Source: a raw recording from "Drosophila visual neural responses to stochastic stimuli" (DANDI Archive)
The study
The authors imaged neurons of the motion-detection circuit in the optic lobe of living fruit flies viewing visual stimuli. Direction-selective T4 cells (light edges) receive excitation from Mi1 and Tm3 and inhibition from Mi4 and CT1. Ion channel expression was altered in single cell types to ask how input timing relates to the speed tuning of motion detection.

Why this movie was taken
It belongs to the set with the bacterial sodium channel NaChBac expressed in Tm3 (female fly); other recordings cover controls and slowpoke overexpression or RNAi. One panel shows two-photon fluorescence (930 nm excitation) of GCaMP6f in Tm3, brighter when calcium rises. No structures are labelled. The clip is a 59.69 s excerpt (195 frames, about 0.31 s apart), each averaging 4 raw frames, so faster changes are blurred. Timing assumes the stated 13 Hz rate (the series header says 3 Hz, taken as an error). Stored frames appear already motion-corrected, which can leave black margins and jumps; 1 px smoothing, fixed contrast, no bleaching correction. Horizontal stripes or uniform flicker are probably stray stimulus light. Stimulus identity and times, scale and orientation are not recorded.

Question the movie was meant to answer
How does calcium signal in NaChBac-expressing Tm3 neurons vary over time and place during a visual-stimulus session?

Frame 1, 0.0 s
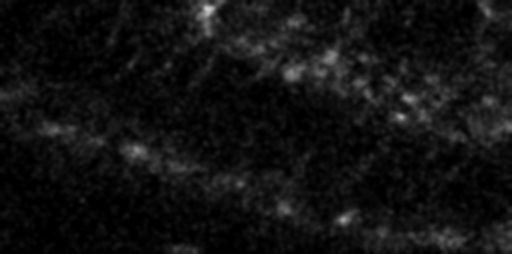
Tm3 neurons carry brightness-increase signals through the columns of the fly's optic lobe. From other work, each has dendrites in the outer medulla, a deeper arbor at medulla layers 9-10 and an axon ending in the lobula. Light onset reduces glutamate release from L1; lifting of that inhibition, together with GABAergic circuits, lets Tm3 depolarize (PMC6845231), calcium enters its terminals and acetylcholine excites T4 dendrites. T4 compares this input with differently timed partners to compute direction. Here Tm3 also carries NaChBac, a slowly inactivating, voltage-gated sodium channel that gives many neurons depolarizations longer than 100 ms but made fly Kenyon cells less excitable (PMC12487611), so its effect on the timing T4 receives cannot be assumed. GCaMP6f reports the resulting calcium, not voltage itself.

At the start, Tm3 neurites fill two roughly parallel bands of puncta separated by a nearly dark gap, with a few faint thin processes running alongside. The bands are probably two arbor layers, and the puncta clusters of terminals or varicosities, repeated column by column; which layers they are cannot be told. Most of the neurites are dim, consistent with low calcium, while scattered puncta are brighter. One frame cannot say whether those are active or simply hold more indicator or membrane, so this serves as the reference for later changes rather than a proven resting state.

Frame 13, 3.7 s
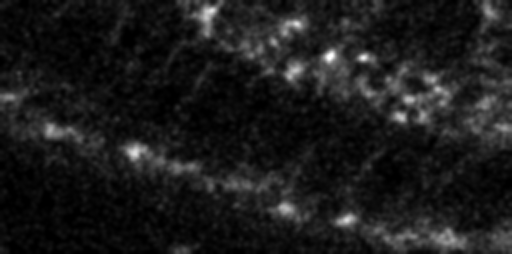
Calcium in the Tm3 arbors first sags, then rises in many columns at once. Both bands dim to a low near 2.5 s, apart from one pair of neighbouring varicosities in the thinner band that brightens briefly at about 0.6-1.2 s. They then recover by 3.1 s and by 3.7 s exceed every earlier level. The same puncta flare in place while the gap between bands stays dark, so the extra signal comes from indicator in the neurites rather than stray light, although a small focus shift could add to it.

A shared rise suggests a common drive, probably a broad brightness increase depolarizing many Tm3 cells, with calcium entering through voltage-gated channels in both arbor layers. NaChBac could amplify or prolong this, but without a control or stimulus record that is a guess. The strongest gains fall on puncta already visible earlier, so these sites probably combine dense indicator with real activity. Whether the rise lasts is not yet known.

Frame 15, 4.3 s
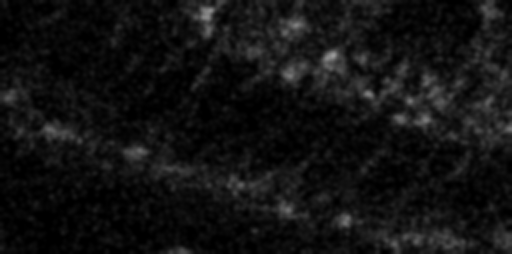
Calcium falls back across the Tm3 arbors almost as quickly as it rose, so the shared activation was a transient, not a sustained state. Puncta in both bands weaken by 4.0 s and are much dimmer by 4.3 s. The decline is uneven: one varicosity in the thinner band stays bright at 4.0 s while its neighbours fade, and a few puncta in the thicker band keep some signal.

Probably the excitatory drive ended or inhibition returned, calcium channels closed, and pumps and buffers cleared the calcium. The fall over about 0.6 s also includes GCaMP6f's own decay, so the voltage may have dropped sooner. NaChBac evidently did not lock these cells into prolonged high calcium here, although whether it lengthened the response cannot be judged without a control.

Thin neurites crossing the gap stand out at 4.0 s as the puncta dim, supporting the idea that Tm3 processes link the two layers; a small focus shift could contribute to both changes.

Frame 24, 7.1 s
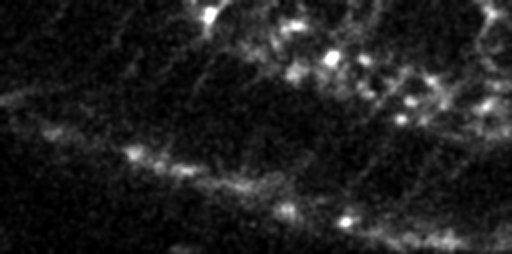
Tm3 arbors are activated again: calcium rises steeply across many columns in both layers, so the earlier transient left the cells able to respond. After 4.3 s a smaller rise at 5.5-5.8 s, strongest at one end of the thinner layer, is gone by 6.2 s. By 6.8 s most sites brighten together, and by 7.1 s several are intense, while the gap between layers stays dark.

Probably a new brightness increase depolarized these cells and opened calcium channels; NaChBac may boost that depolarization, but nothing here isolates its effect. Two main rises about 3.4 s apart do not establish a rhythm.

The recruitment is not uniform. The end that led at 5.5-5.8 s, when it was brighter than in the 3.7 s transient, has lost about half its signal by 6.5 s and stays low at 7.1 s while its neighbours rise two- to threefold. Those columns may view a part of the scene with different light history, which fits Tm3's local receptive fields, although a neurite newly visible beside them suggests that a focus shift could contribute.

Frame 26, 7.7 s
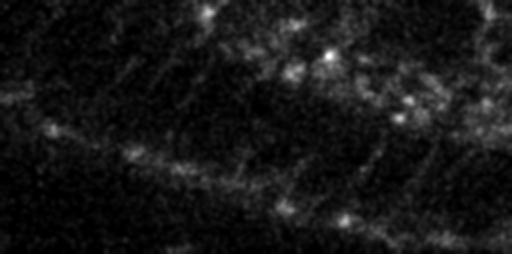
Tm3 arbors clear calcium again, so this second activation is also a brief transient. Both layers dim together by 7.4 s and further by 7.7 s. Probably the depolarizing drive ended, calcium channels closed, and buffering and extrusion took over, with GCaMP6f's own decay setting part of the pace. A second fall within about 0.6 s strengthens the view that Tm3 with NaChBac can still end a response, though not that its timing is normal.

The varicosities do not decline in step. In the thicker layer the brightest one is still intense at 7.4 s and remains the brightest at 7.7 s, a small neighbour fades almost to the level of the surrounding arbor, and a broader cluster beside them changes little. These sites may differ in peak calcium, clearance or indicator content, and saturation at the brightest site could hide its early decline.

Neurites crossing the gap stand out again as the puncta dim, as at 4.0 s; slower calcium decay in these processes or a repeated small focus shift could explain this.

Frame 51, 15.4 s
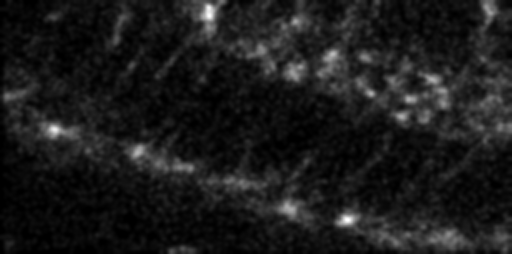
Tm3 arbors pass through a quiet stretch and are then recruited a third time. Calcium stays low to moderate after 7.7 s, with the thinner layer lowest near 9.2 s. Two small events interrupt the quiet: one broad cluster in the thicker layer brightens almost alone near 10.5 s, and both layers lift briefly at 12.0 s. Varicosities in both layers then brighten together from 14.2 s, peak at 14.5 s, sag by 15.1 s and rise again at 15.4 s, so this is two brief responses rather than one long one. The drive probably returned as successive brightness increases. The bout begins roughly ten seconds after the first one, which leaves a repeating stimulus block possible though not shown by two bouts.

Individual sites change rank: the thicker layer's former brightest varicosity fades close to its neighbours' level, while the bright cluster at that layer's edge becomes the strongest there from 14.2 s. Indicator content alone cannot explain that reversal, and neither can it explain one cluster brightening alone, so local activity probably differs between columns. Fine neurites beside the thicker layer also sharpen, however, so a focus shift probably contributes.

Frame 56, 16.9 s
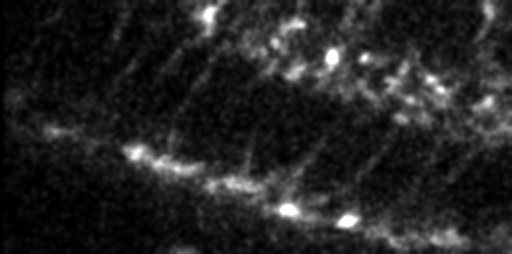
Tm3 arbors hold and then build their calcium instead of clearing it, so this activation outlasts the earlier brief ones. The central thinner layer stays raised from 15.7 s, with its two later-intense varicosities still climbing, and jumps at 16.9 s, when those two and one in the thicker layer become intense. Calcium entry is probably exceeding removal, either because light keeps driving the cells or because successive inputs arrive before the previous calcium clears. Slowly inactivating NaChBac could prolong depolarization, but the earlier rapid falls show that long responses are not obligatory.

The columns do not act together: one end of the thinner layer stays bright with the centre until 16.3 s, then loses half its signal by 16.9 s, just as its neighbours jump. The same handover, from end to centre, preceded the 7.1 s peak about ten seconds earlier. Its recurrence fits local receptive fields driven by a repeated stimulus, although a tilt in focus could contribute.

Neurites crossing the gap brighten with the puncta here, so dimming of the puncta is not required for them to stand out.

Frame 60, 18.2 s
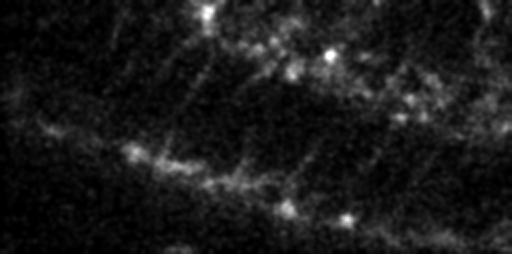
Tm3 arbors now clear the calcium of the longer activation, but more gradually than before. The two intense varicosities in the thinner layer stay near their peak through 17.5 s, drop by 17.8 s and are still above their surroundings at 18.2 s. The thinner layer takes about 1.2 s to lose half its rise, whereas the earlier falls were nearly complete in about 0.6 s. Probably drive weakened and extrusion overtook entry. A larger calcium load, lingering input or NaChBac could each slow recovery, and saturation at these sites may hide an early decline.

Recovery differs between sites. In the thicker layer, the brightest varicosity stays prominent to the end, while its small neighbour has faded into the arbor by 17.8-18.2 s. A bright cluster at the edge of that layer changes little, so entry there is probably still matching removal.

At 17.2 s one thin neurite can be followed down to an intense varicosity, supporting the view that these crossing processes supply the thinner layer's arbors. The neurites stay bright through 17.5 s and dim with the centre, so they probably carry its calcium signal, although their outlines also change slightly with focus.

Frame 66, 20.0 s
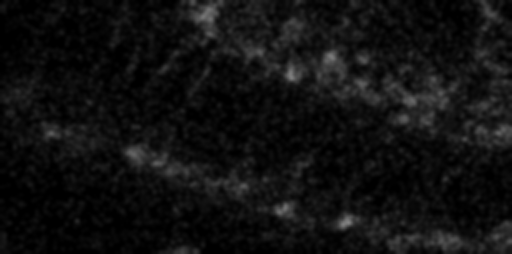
Tm3 arbors finish clearing the calcium of the long activation and settle into a low state, with no new recruitment. The central thinner layer loses most of its remaining signal between 18.2 and 18.8 s and then fades slowly, so by 20.0 s both layers are dim, much as at the earlier lows. From the peak near 17 s, about four fifths of the rise is gone within 1.9 s and the rest by about 3 s. That is longer than GCaMP6f's own decay would usually explain, so weakening input or slow calcium removal probably contributes. NaChBac could prolong it, but that remains untested here.

The thicker layer's brightest varicosity has been declining since 17.5 s but still stands out at 18.5 s; it then drops by a third by 18.8 s and merges with its neighbours, suggesting that local calcium entry ended later there. The bright cluster at that layer's edge gives way earlier, falling by 18.5 s, so its calcium is not fixed. Neurites near the thinner layer disappear while some beside the thicker layer remain, so a slight focus tilt may add to the dimming.

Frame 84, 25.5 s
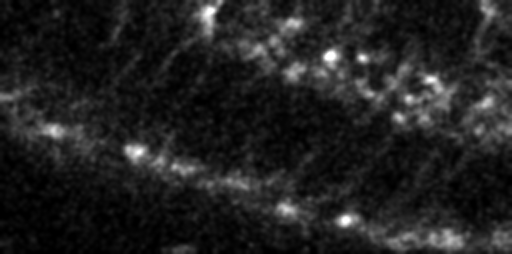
Tm3 arbors leave their low state through two bursts of activation, the second stronger. Calcium is low through 20.9 s and creeps up to 22.8 s. Varicosities in both layers jump at 23.1 s and stay raised to 24.0 s, lose all of that gain by 24.9 s, the lowest point since 2.5 s, and by 25.5 s exceed it. Probably separate brightness increases depolarized the cells in close succession. The larger second response could reflect stronger light drive or greater channel recruitment, with NaChBac a possible contributor. The full return to baseline between them shows that these cells can still separate inputs about 2 s apart.

Recruitment is broad: the thinner layer brightens along its whole length, including the end that has faded before each strong central peak. That end was also bright with the centre ten seconds earlier, so it may take part early in each bout and withdraw later. In the thicker layer, two neighbouring varicosities gain most, overtaking one that was comparably bright at 20.0 s. Active varicosities there also outline dark pockets, probably occupied by unlabelled neurites of other cell types. A slight focus change may add to this sharper pattern.

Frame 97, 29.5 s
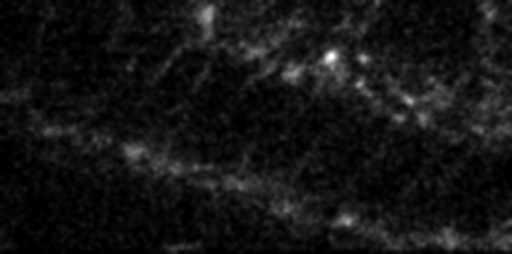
Tm3 arbors dip, are driven to the strongest thinner-layer peak so far, and then return to a low state. Both layers ease to 26.5 s, surge by 26.8 s and keep climbing to 27.4 s, when the central stretch and its varicosities are intense; calcium is already falling at 27.7 s and declines in stages to 29.5 s. Probably drive weakened briefly, further brightness increases reopened calcium channels, and removal then overtook entry. The surge within about 0.3 s shows that these NaChBac-expressing cells can be driven again before calcium has fully cleared. The slower final decline could reflect tapering input, accumulated calcium or prolonged depolarization.

One end of the thinner layer loses half or more of its signal between 26.5 and 27.4 s, exactly while the centre climbs. This is the third such handover, at about ten-second spacing after those near 6.5 and 16.6 s, which fits columns following a repeated stimulus with different timing better than a chance focus tilt. The opposite end peaks with the centre but dims sooner, by 28.3 s. The thicker layer's brightest varicosity dips at 28.6 s, brightens again to 29.2 s and remains prominent at 29.5 s, so part of its lingering signal is probably renewed entry.

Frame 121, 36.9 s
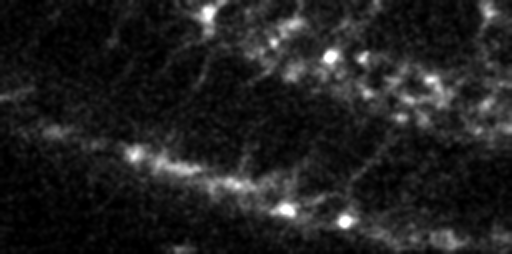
Tm3 arbors stay in a low-calcium state for about two seconds, then climb in steps and are strongly recruited again. Calcium is low from 29.8 to 31.4 s, lifts briefly at 31.7-32.0 s, falls back at 32.3 s, and from 32.6 to 35.7 s wavers at a moderate, slowly rising level. After a sharp dip at 36.0 s it reaches a marked peak at 36.9 s. Probably a series of brightness increases drove the cells, and at the end calcium entry outran removal in many columns; NaChBac may strengthen this.

The last step is local: in the thinner layer the central stretch and two varicosities become intense between 36.6 and 36.9 s, while one end, bright at 35.7 s, falls to its lowest level in several seconds. This repeats the handover seen near 6.5, 16.6 and 27 s, so columns with different light histories under a repeating stimulus are now the likelier reading, with focus tilt not excluded. The thicker layer's brightest varicosity falls at 30.8 s, recovers at 32.0 s and fades again before the final rise, so richer indicator alone cannot explain its earlier prominence.

A thin process now spans most of the gap toward one intense varicosity, further supporting a link between layers.

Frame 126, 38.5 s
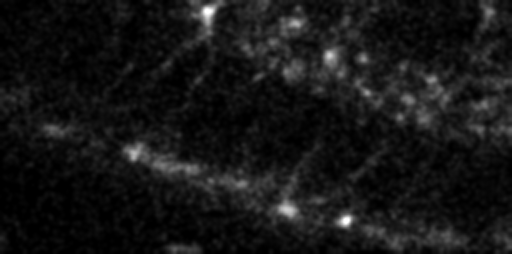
Tm3 arbors clear calcium from this strong activation gradually, with no new recruitment. Both layers decline from 36.9-37.2 s, and by 38.5 s the central thinner layer is dim but still above the gap. The thinner layer takes about 1.2 s to lose half its rise, slower than the first two falls, and resembles the recovery after 17 s. Probably drive tapered while buffering and extrusion overtook entry; a larger calcium load or NaChBac could slow it, but strong peaks followed by slow recovery do not separate these.

Sites let go at different times. In the thicker layer, a small varicosity fades through 37.5-37.8 s, whereas its bright neighbour stays intense through 37.8 s and drops most at 38.5 s. The bright cluster at that layer's edge is slower still, peaking only at 37.5 s. The two intense thinner-layer varicosities ease together by 37.8 s and both stay well above their surroundings at 38.5 s, though saturation may hide their early loss. The end that withdrew before the peak stays low throughout.

Thin crossing neurites persist, one now reaching one of those two varicosities, but their signal falls with the centre, so they share its calcium change to some degree.

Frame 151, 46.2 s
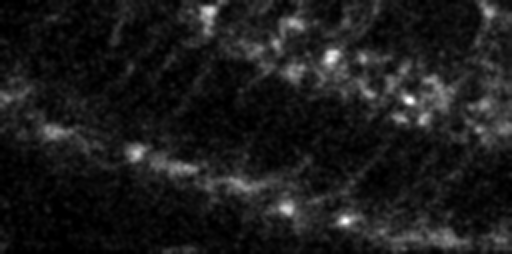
Tm3 arbors finish clearing calcium, rest, and are then recruited again in repeated bursts. A partial rebound at 38.8 s delays the fall; calcium is low by 40.6 s, stays there, and touches the deepest point so far at 42.5 s. Both layers then flare at 43.1 s, fall back by 43.4 s, peak at 44.0 s and go on rising and sagging at intervals of about a second up to 46.2 s. Drive probably lapsed, then returned as closely spaced brightness increases. The dips show that calcium was partly cleared between them rather than simply held up; NaChBac could still raise the floor.

Sites differ in timing and gain. A bright cluster at the thicker layer's edge holds its calcium through 39.7 s, then collapses by 40.3-40.9 s. In the same layer, a varicosity beside a dark pocket brightens in bursts, at 44.0 s and again at 46.2 s, well above its 38.5 s level, whereas the thinner layer's two formerly intense varicosities recover only partly. One end of the thinner layer takes part in every burst. This suggests different local input, though focus may contribute.

Crossing neurites are clear at 39.7 s but faint at 42.5 s, when the arbors are lowest, so their calcium varies as well.

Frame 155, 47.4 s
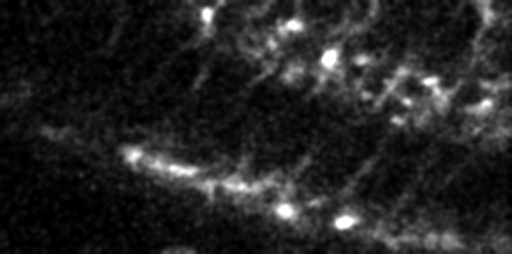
Tm3 arbors hold a moderate calcium level and are then driven to a new, stronger peak. The thinner layer changes little through 46.8 s, then its central stretch and two varicosities rise sharply by 47.1 s; the central stretch climbs further at 47.4 s. Probably a fresh brightness increase, or release from inhibition, reopened calcium channels before the earlier load had cleared. NaChBac could add to this, but the step itself shows that new entry, not simply held calcium, made the peak.

One end of the thinner layer loses about half or more of its signal between 46.8 and 47.1 s, just as the centre rises. The same handover came near 6.5, 16.6, 27 and 36.7 s, about ten seconds apart each time. Such regular spacing is what a repeated stimulus would give, with the end's columns losing their drive just before the centre gives its largest response. Neurites in the thicker layer sharpen at 47.4 s, so tissue movement or focus tilt could still add to it.

In the thicker layer, the varicosity by the dark pocket falls by 46.5 s and stays lower, while a nearby site brightens by 47.1 s, again suggesting unequal local drive.

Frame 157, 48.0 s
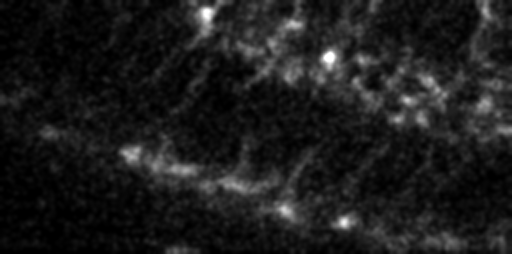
Tm3 arbors begin to clear calcium quickly from one of the strongest peaks of the recording. The thinner layer's central stretch dims by 47.7 s and again by 48.0 s, and its two intense varicosities shrink to moderate signals. Probably the drive ended, calcium channels closed, and buffering and extrusion took over. About half of the rise is lost in 0.6 s, faster than after the 16.9 and 36.9 s peaks but less complete than the first two transients, so a strong peak need not be followed by an equally slow start of recovery; how long input lasts probably matters too. NaChBac's effect on this timing remains untested.

Sites again release at different times. A varicosity beside the central stretch holds until 47.7 s and fades only by 48.0 s, while the thicker layer's brightest varicosity stays intense throughout, perhaps saturated or still receiving input. Different crossing neurites become visible as others fade, so a slight focus shift probably adds to the dimming.

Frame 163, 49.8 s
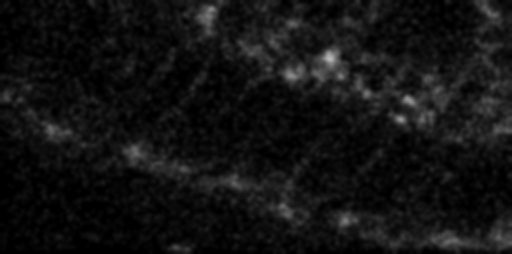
Tm3 arbors finish clearing the 47.4 s peak, with no broad new recruitment. In the central thinner layer, calcium drops through 48.6 s, then changes little before sagging further by 49.8 s. Probably most of the drive ended early, leaving slow extrusion or weak residual input as a tail, which NaChBac could affect.

The thicker layer's brightest varicosity declines more slowly and still stands out at 48.9 s, then drops by 49.2 s. A cluster at that layer's edge fades sharply at 48.6 s but partly recovers at 48.9 s, so small local inputs probably persist. Local entry probably lasted longer at the brightest site, although saturation may hide its earlier decline.

The end of the thinner layer that withdrew before the peak stays low and regains only a little signal by 49.8 s, far short of its level at 46.8 s, so its columns are silent while the centre recovers. Crossing neurites fade along with the centre, and the thicker layer's bright site broadens too, so a small focus change may be added to the calcium fall.

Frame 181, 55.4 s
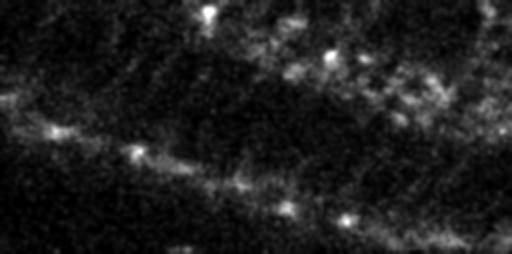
Tm3 arbors reach one of their deepest calcium lows, then are recruited across both layers and held active for about three seconds. Calcium bottoms near 50.8 s, recovers slightly at 51.4 s and rises steeply at 52.3-52.6 s. It eases a little at 53.5-53.8 s before most varicosities grow brighter at 55.4 s. Probably a brightness increase opened calcium channels and continuing or repeated drive then balanced removal. NaChBac could help sustain the plateau, but brief dips may be missed.

Both ends of the thinner layer brighten with the centre at 52.6 s. The same joint rise opened the earlier bouts, near 23 and 43 s, so the end that fades before each strong central peak belongs to the first part of every bout rather than opposing the centre throughout. The return of this order about every ten seconds argues for a repeated stimulus more than for a wandering focus.

Sites still diverge later: that end dips at 53.8 s and is strongly bright again at 55.4 s, while the centre stays moderate. In the thicker layer, a small varicosity beside the brightest one dips at 53.5 s and recovers, and neurites around a dark pocket gain signal, suggesting unequal local input.

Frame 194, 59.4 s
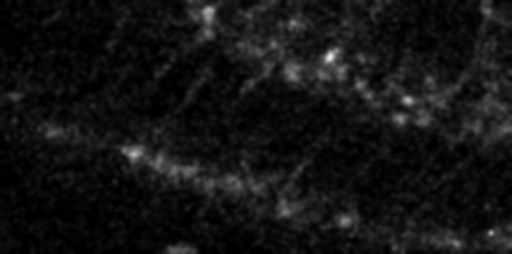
Tm3 arbors end the three-second plateau, are driven to another strong peak, and are clearing calcium again as the excerpt closes. Both layers dim by 56.0 s, lift at 56.9 s, dip at 57.2 s and jump at 57.5 s, when the central thinner layer, its two varicosities and the thicker layer's brightest varicosity become intense. This peak exceeds the one at 55.4 s and is close to those near 17, 27 and 47 s. Probably renewed drive or release from inhibition reopened calcium channels, then removal overtook entry: about two thirds of the rise is gone by 58.2 s and a tail remains at 59.4 s. NaChBac could shape this, but the activity was clearly not locked on.

Columns again differ in timing. One end of the thinner layer loses calcium from 55.7 s, most abruptly at its tip between 56.6 and 57.2 s, and misses the peak, the sixth such handover. Just beyond it, the nearest part of the central stretch peaks with the centre at 57.5 s and then holds longest, through 58.8 s. Crossing neurites brighten with this peak and fade after it, so they mainly follow calcium, though focus may contribute. Across the recording, Tm3 calcium rises in bouts that return about every ten seconds, broadly shared but with the end of the thinner layer leading and the centre peaking last.

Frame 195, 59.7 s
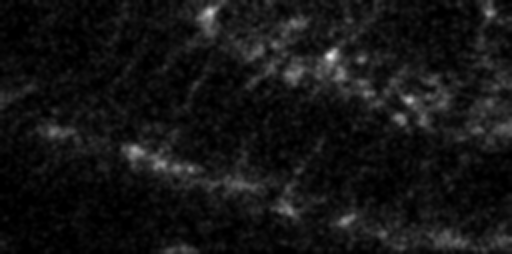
Tm3 arbors hold a low-to-moderate calcium level as the excerpt ends, with no new recruitment. Most varicosities in both layers keep nearly the signal they had at 59.4 s. The middle of the central thinner layer is slightly dimmer, while the part nearest the end that missed the rebound stays brighter, so the uneven release continues. Removal is probably close to balanced by weak residual entry, but 0.3 s is too short to tell a pause from slow decline.

Neurites outline a dark pocket in the thicker layer again, while a long process beside it fades and crossing neurites change outline. Because the varicosities barely change, a small focus shift explains this better than new calcium entry. The recording therefore ends between activations, and without stimulus times or a control, NaChBac's effect on Tm3 timing stays unresolved.

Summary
Tm3 neurons carry brightness-increase signals to the motion circuit. From other work, light onset depolarizes them, calcium enters their terminals and acetylcholine excites T4. Here GCaMP6f reports calcium in two bands of Tm3 varicosities, probably two arbor layers, joined by thin crossing neurites.

Calcium rises in bouts that return about every 10 s, in both layers almost together. Each bout starts with a joint rise (near 3.7, 14, 23, 33, 43 and 52.5 s), continues as briefer bursts, and ends in its largest central peak (7.1, 16.9, 27.4, 36.9, 47.4 and 57.5 s). Calcium then clears, within about 0.6 s after the 3.7 and 7.1 s rises but over 1-3 s after the later peaks, to lows near 20, 30.5, 42.5 and 50.8 s. The crossing neurites follow the same course. A repeated stimulus probably drives the cycle, with clearance following when drive weakens.

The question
Over time, Tm3 calcium follows a cycle of close to 10.0 s, with lower calcium for several seconds of each, no lasting lock-on and little trend: the arbors at 59.7 s are only slightly brighter than at 0.0 s. The cycle is not peculiar to NaChBac. A control fly and flies with raised or reduced slowpoke show it too, as alternating active and quiet spells of about 5 s; of two other NaChBac flies, one shows it and one shows only small fluctuations. In place, the layers rise together, but one end of the thinner layer leads. It is bright with the centre early in each bout, falls about half a second before the strong peak, and stays dim while the centre is intense (bright at 15.7 s, dim at 17.2 s; bright at 46.8 s, dim at 47.4 s). Stimulus times are not stored and each recording samples a different fly and site, so neither the visual cause nor NaChBac's effect can be assigned.

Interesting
1. One end of the thinner layer falls silent just before its centre peaks, in all six cycles. Its columns may see a different part of the stimulus, or the centre may be released from surround inhibition when the stimulus changes. The timing is secure; the cause is not. A second NaChBac fly also has one end fading before a late central peak, which argues against chance focus drift, and sideways image shift does not follow the cycle; an axial movement locked to the stimulus remains possible. Receptive-field mapping with a calcium-insensitive reference fluorophore would test this.

2. The largest response comes at the end of each bout. The control recording instead holds a plateau of about 5 s and then falls, without such a late dominant peak. NaChBac could cause the late peak, but so could a different recording site or stimulus, so confidence is low. Matched sites and known stimulus times in several flies per genotype are needed.

3. Clearance varies: nearly complete in about 0.6 s after the first transients, but four fifths complete only after 1.9 s at 16.9 s and 3.1 s at 36.9 s, where a small rebound delays it. Longer input, greater calcium load or prolonged depolarization could slow it. Single varicosities also differ; the thicker layer's brightest declines from 17.5 s and drops most sharply between 18.5 and 18.8 s, after its small neighbour has faded, though saturation blurs its start. Light pulses of graded duration with voltage imaging, lower gain and non-NaChBac controls could separate these.

